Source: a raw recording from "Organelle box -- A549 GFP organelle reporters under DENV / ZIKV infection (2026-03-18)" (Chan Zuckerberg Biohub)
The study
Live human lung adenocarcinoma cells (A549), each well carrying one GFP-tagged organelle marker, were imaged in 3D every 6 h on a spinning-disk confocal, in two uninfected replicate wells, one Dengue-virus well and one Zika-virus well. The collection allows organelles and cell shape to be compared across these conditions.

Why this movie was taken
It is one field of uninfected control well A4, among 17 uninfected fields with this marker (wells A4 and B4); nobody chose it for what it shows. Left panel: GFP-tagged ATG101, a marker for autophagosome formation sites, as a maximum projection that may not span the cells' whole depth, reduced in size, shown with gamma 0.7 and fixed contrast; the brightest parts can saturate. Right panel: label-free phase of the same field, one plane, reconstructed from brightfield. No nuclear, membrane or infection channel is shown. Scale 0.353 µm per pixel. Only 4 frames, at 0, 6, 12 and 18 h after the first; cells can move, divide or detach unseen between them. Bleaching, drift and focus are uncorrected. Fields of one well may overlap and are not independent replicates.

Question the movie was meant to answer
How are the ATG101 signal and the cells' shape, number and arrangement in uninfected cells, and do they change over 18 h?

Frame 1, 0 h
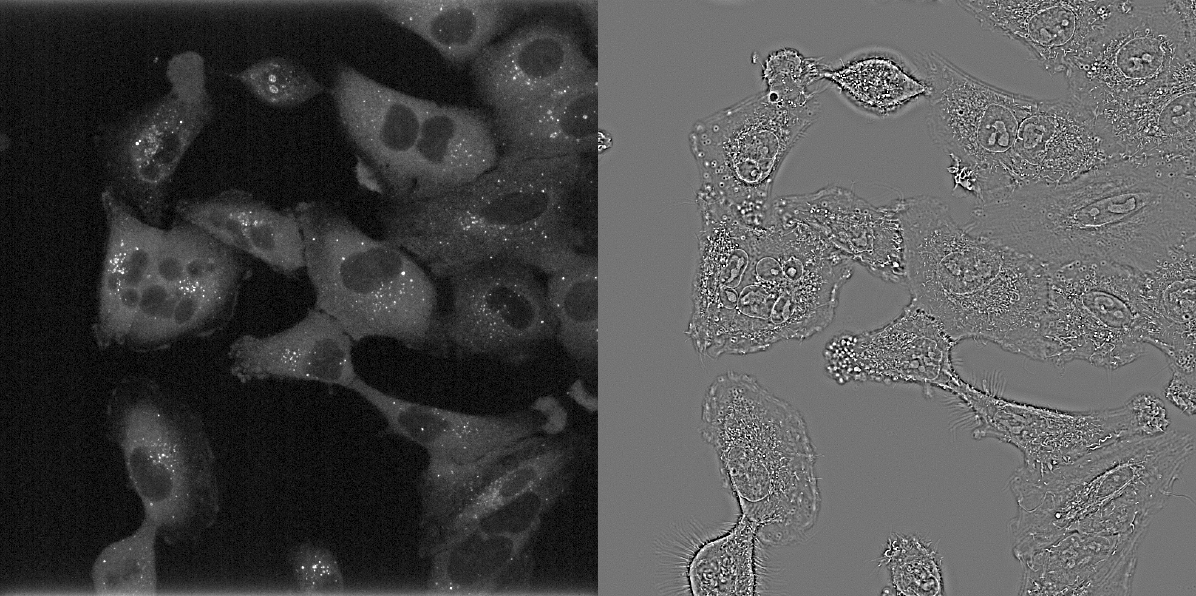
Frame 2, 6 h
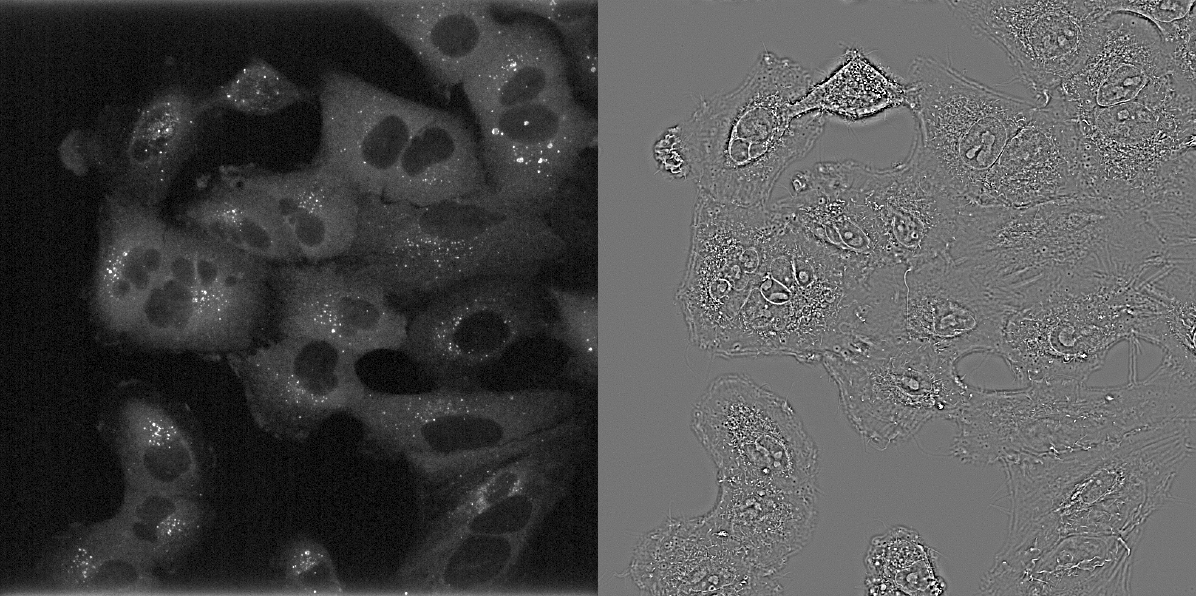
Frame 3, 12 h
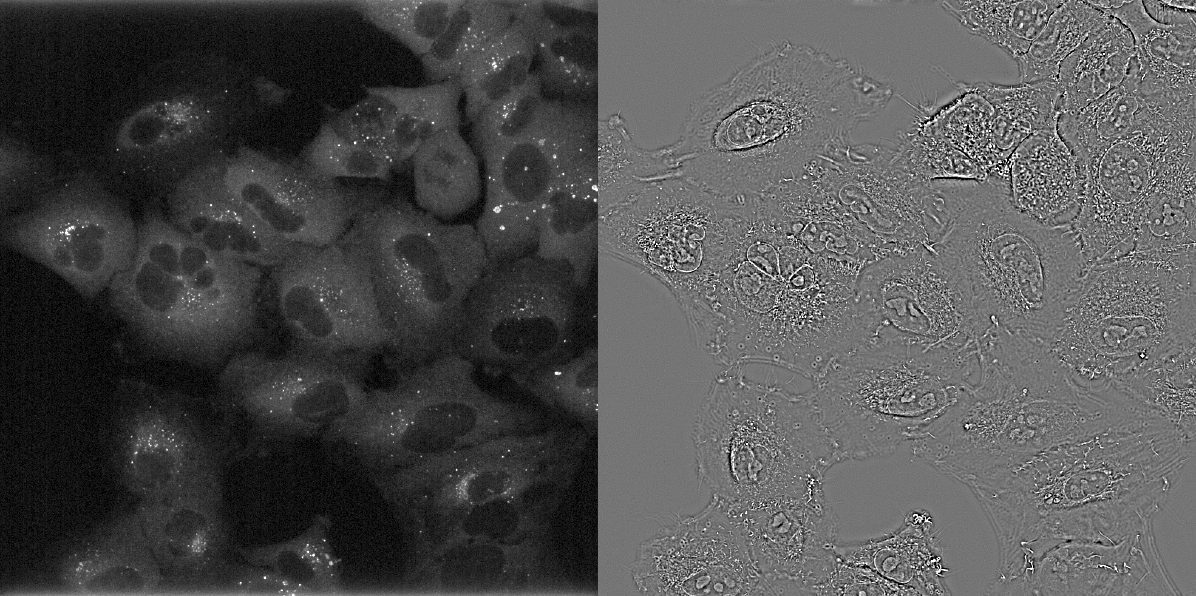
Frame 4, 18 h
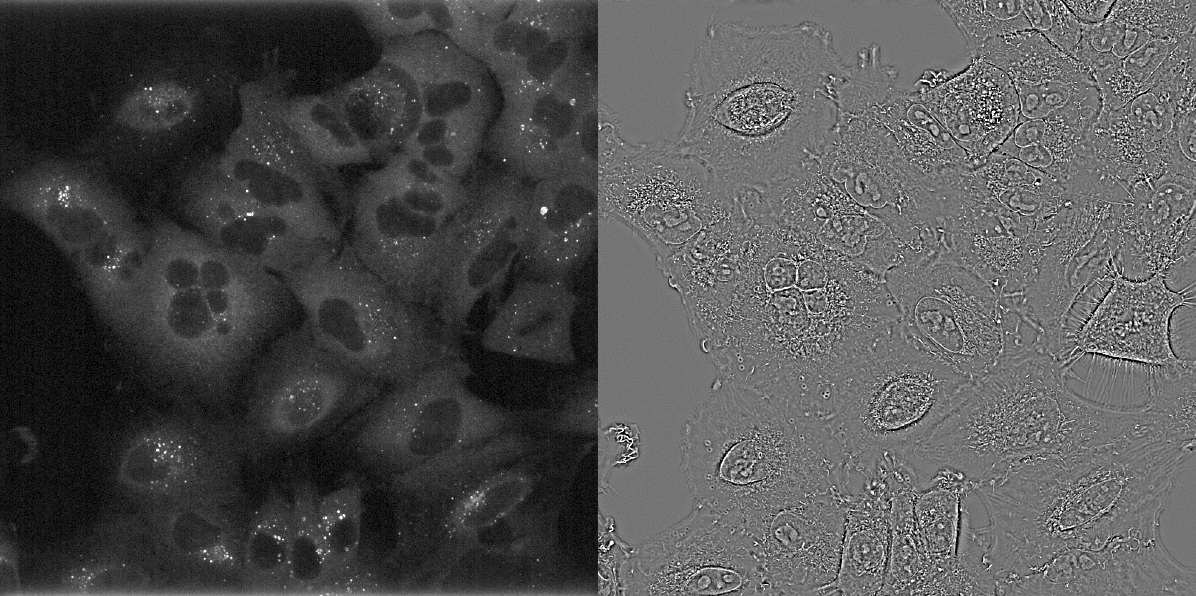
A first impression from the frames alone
A binucleate cell is replaced by a probable mitotic cell, then by two neighbours with several unequal nuclei each. Seen: one flat cell has two similar nuclei at 0 and 6 h. At 12 h a compact cell with no nuclear outline, two faint irregular shadows and very few ATG101 puncta lies there. At 18 h two flat cells with clusters of unequal nuclear profiles occupy the site. Established: tetraploid cells often carry extra centrosomes and can missegregate chromosomes or divide multipolarly, leaving micronucleated daughters. Inference: this is one lineage in which a binucleate cell divided abnormally. If so, the multinucleate state here reproduces itself rather than arresting the cell. The 6 h gaps leave lineage unproven.

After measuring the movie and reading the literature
Paired nuclei, possible division, then multinucleate-looking neighbours
At one spot among untreated lung cancer cells, two side-by-side nuclei were followed 6 h later by a cell that may have been dividing and after 12 h by two cells that each seem to hold about three unequal nuclei, but other cells were there too and six-hour gaps mean parentage cannot be shown.

The first reader proposed that one binucleate A549 cell divided abnormally and left two multinucleate daughters. That needs minute-scale tracking, a DNA marker and a membrane marker. None is available, so the lineage is untested, and 0 tracked lineages support it.

What is seen, at one site, is this. At 0 and 6 h a bright outline holds two nuclei. At 12 h a compact cell has no nuclear envelope in the single phase plane, two irregular GFP shadows, and no puncta above the strict threshold. At 18 h two neighbours each appear to hold about three unequal nuclei.

The compact cell is perhaps mitotic (about 60%). Evidence against is substantial. Two of two metaphase cells examined elsewhere show a clear bar in GFP and grains in phase at the plate, and this cell shows neither. Its deeper shadow, 0.64 of cytoplasm, is close to the 0.56-0.59 of intact neighbouring nuclei. Its lack of puncta fits published mitotic repression of autophagy initiation, but metaphase and interphase puncta densities overlap here.

The chain omits two other bright bodies that already have nuclei at 12 h. Three bright bodies surround the same dim cell at both 12 and 18 h, in the same order. The upper 18 h cell is better matched to one of those bodies than to the compact cell. The starting pair might also be two touching cells: a phase line runs between and beyond the nuclei. However, the line is not darker than the darkest 1% of random segments, and GFP does not dip across it, so this remains a suspicion.

My least unsatisfactory reading is two apposed cells, one divided before 12 h and one becoming the compact cell (about 35%). It fits poorly too: nuclear counts do not match between 12 and 18 h, and the second cell would have to fail division. The proposed chain has about 20%, a three-way division about 20%, and migration or a hidden nucleus about 25%.

Projection could contribute: a maximum projection can merge touching cells, hide nuclei and inflate the nuclei per outline, and the lower 18 h cell may itself be two.

The full sequence appeared in 0 of 5 other movies, although cells with more than one nucleus seemed present in all five by eye. No paper accompanies the record. The nearest opened paper tracked abnormal divisions of binucleate human bronchial cells. What remains new is at most one unproven example in untreated A549.

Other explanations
A. First reader's chain (one binucleate cell, one mitosis, two multinucleate daughters): about 20%. For: place, similar GFP, straight border between upper and lower, no GFP dip between the starting nuclei, the two shadows lie roughly along the later upper-lower axis. Against: leaves the nucleated 12 h left and top-right bodies without an origin, and top-right without an 18 h match.
B. One binucleate cell divided three ways before 12 h, the compact cell being a daughter without visible nuclei yet: about 20%. For: three bodies at 12 and 18 h; summed footprint 1377 µm² against 1902 µm² at 6 h. Against: sisters should re-form nuclei together, yet two have them and one does not.
C. Cells moved in, or the compact cell is a thick interphase cell with a hidden or out-of-plane nucleus: about 25%. For: D moved in between frames; the right neighbour's GFP (40) matches the site's cells (38-42 at 12 h, 35 at 6 h), so brightness cannot exclude it; deep shadow. Against: no other bright cell is seen entering, and the starting cell must then have left unseen.
Projection effect on the counts (acts with any of these): a maximum projection can merge stacked or touching cells into one outline, hide nuclei under cytoplasm, and make two cells look multinucleate. Phase shows a border between upper and lower at 18 h, but a phase line also runs beside one nucleus inside the lower cell, so lower could itself be two cells.

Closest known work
Nearest opened: PMC5355243 (passages). Tracked live imaging plus FISH in chrysotile-treated human bronchial epithelial and mesothelial cells: binucleate cells undergo tripolar or bipolar divisions giving aneuploid daughters. Same: abnormal division of binucleate human cells. Differs: asbestos, other cell lines, lineage tracked; most aneuploid daughters of multipolar divisions were mononucleate (15/24 and 12/20). What would be left as new is only an untreated A549 example with multinucleate daughters, which this movie does not establish.
PMC6721694 (passages): heat-stressed MGC-803 and MCF-7; polyploid cells from failed cytokinesis or fusion survive and often divide multipolarly. Differs: heat, cell lines.
PMC7138195 (passages): autophagy initiation is repressed in mitosis, judged by ATG13 and WIPI2 puncta. ATG101 not checked.
Abstracts only, not opened: PMC4891019, PMC2289843, PMC3208627, PMC13325660 (multipolar mitosis after failed cytokinesis, near-random segregation, p53, spontaneous viable cases); PMC6199859 (drug-induced multinucleate A549 cells resume division); PMC7282624 (ULK1-ATG13 phosphorylation in mitosis). Checks.

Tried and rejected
GFP brightness as lineage tag: neighbours overlap. Automatic nuclear areas: many leaked into background (values above 28,000 µm²), so only the 0 h pair is quoted. Random-segment border test: inconclusive and unequally searched; my first draft overstated it as the darkest 1-2%. Drift by phase correlation: zero or nonsense. Loose puncta threshold: 14 negative minima against 38 positive peaks at threshold 12 in the 6 h cell, so the higher thresholds are preferred. Third control in a check (other5 frame 2) fell on empty background because I gave the wrong folder; the intended round cell (other4) was not measured.

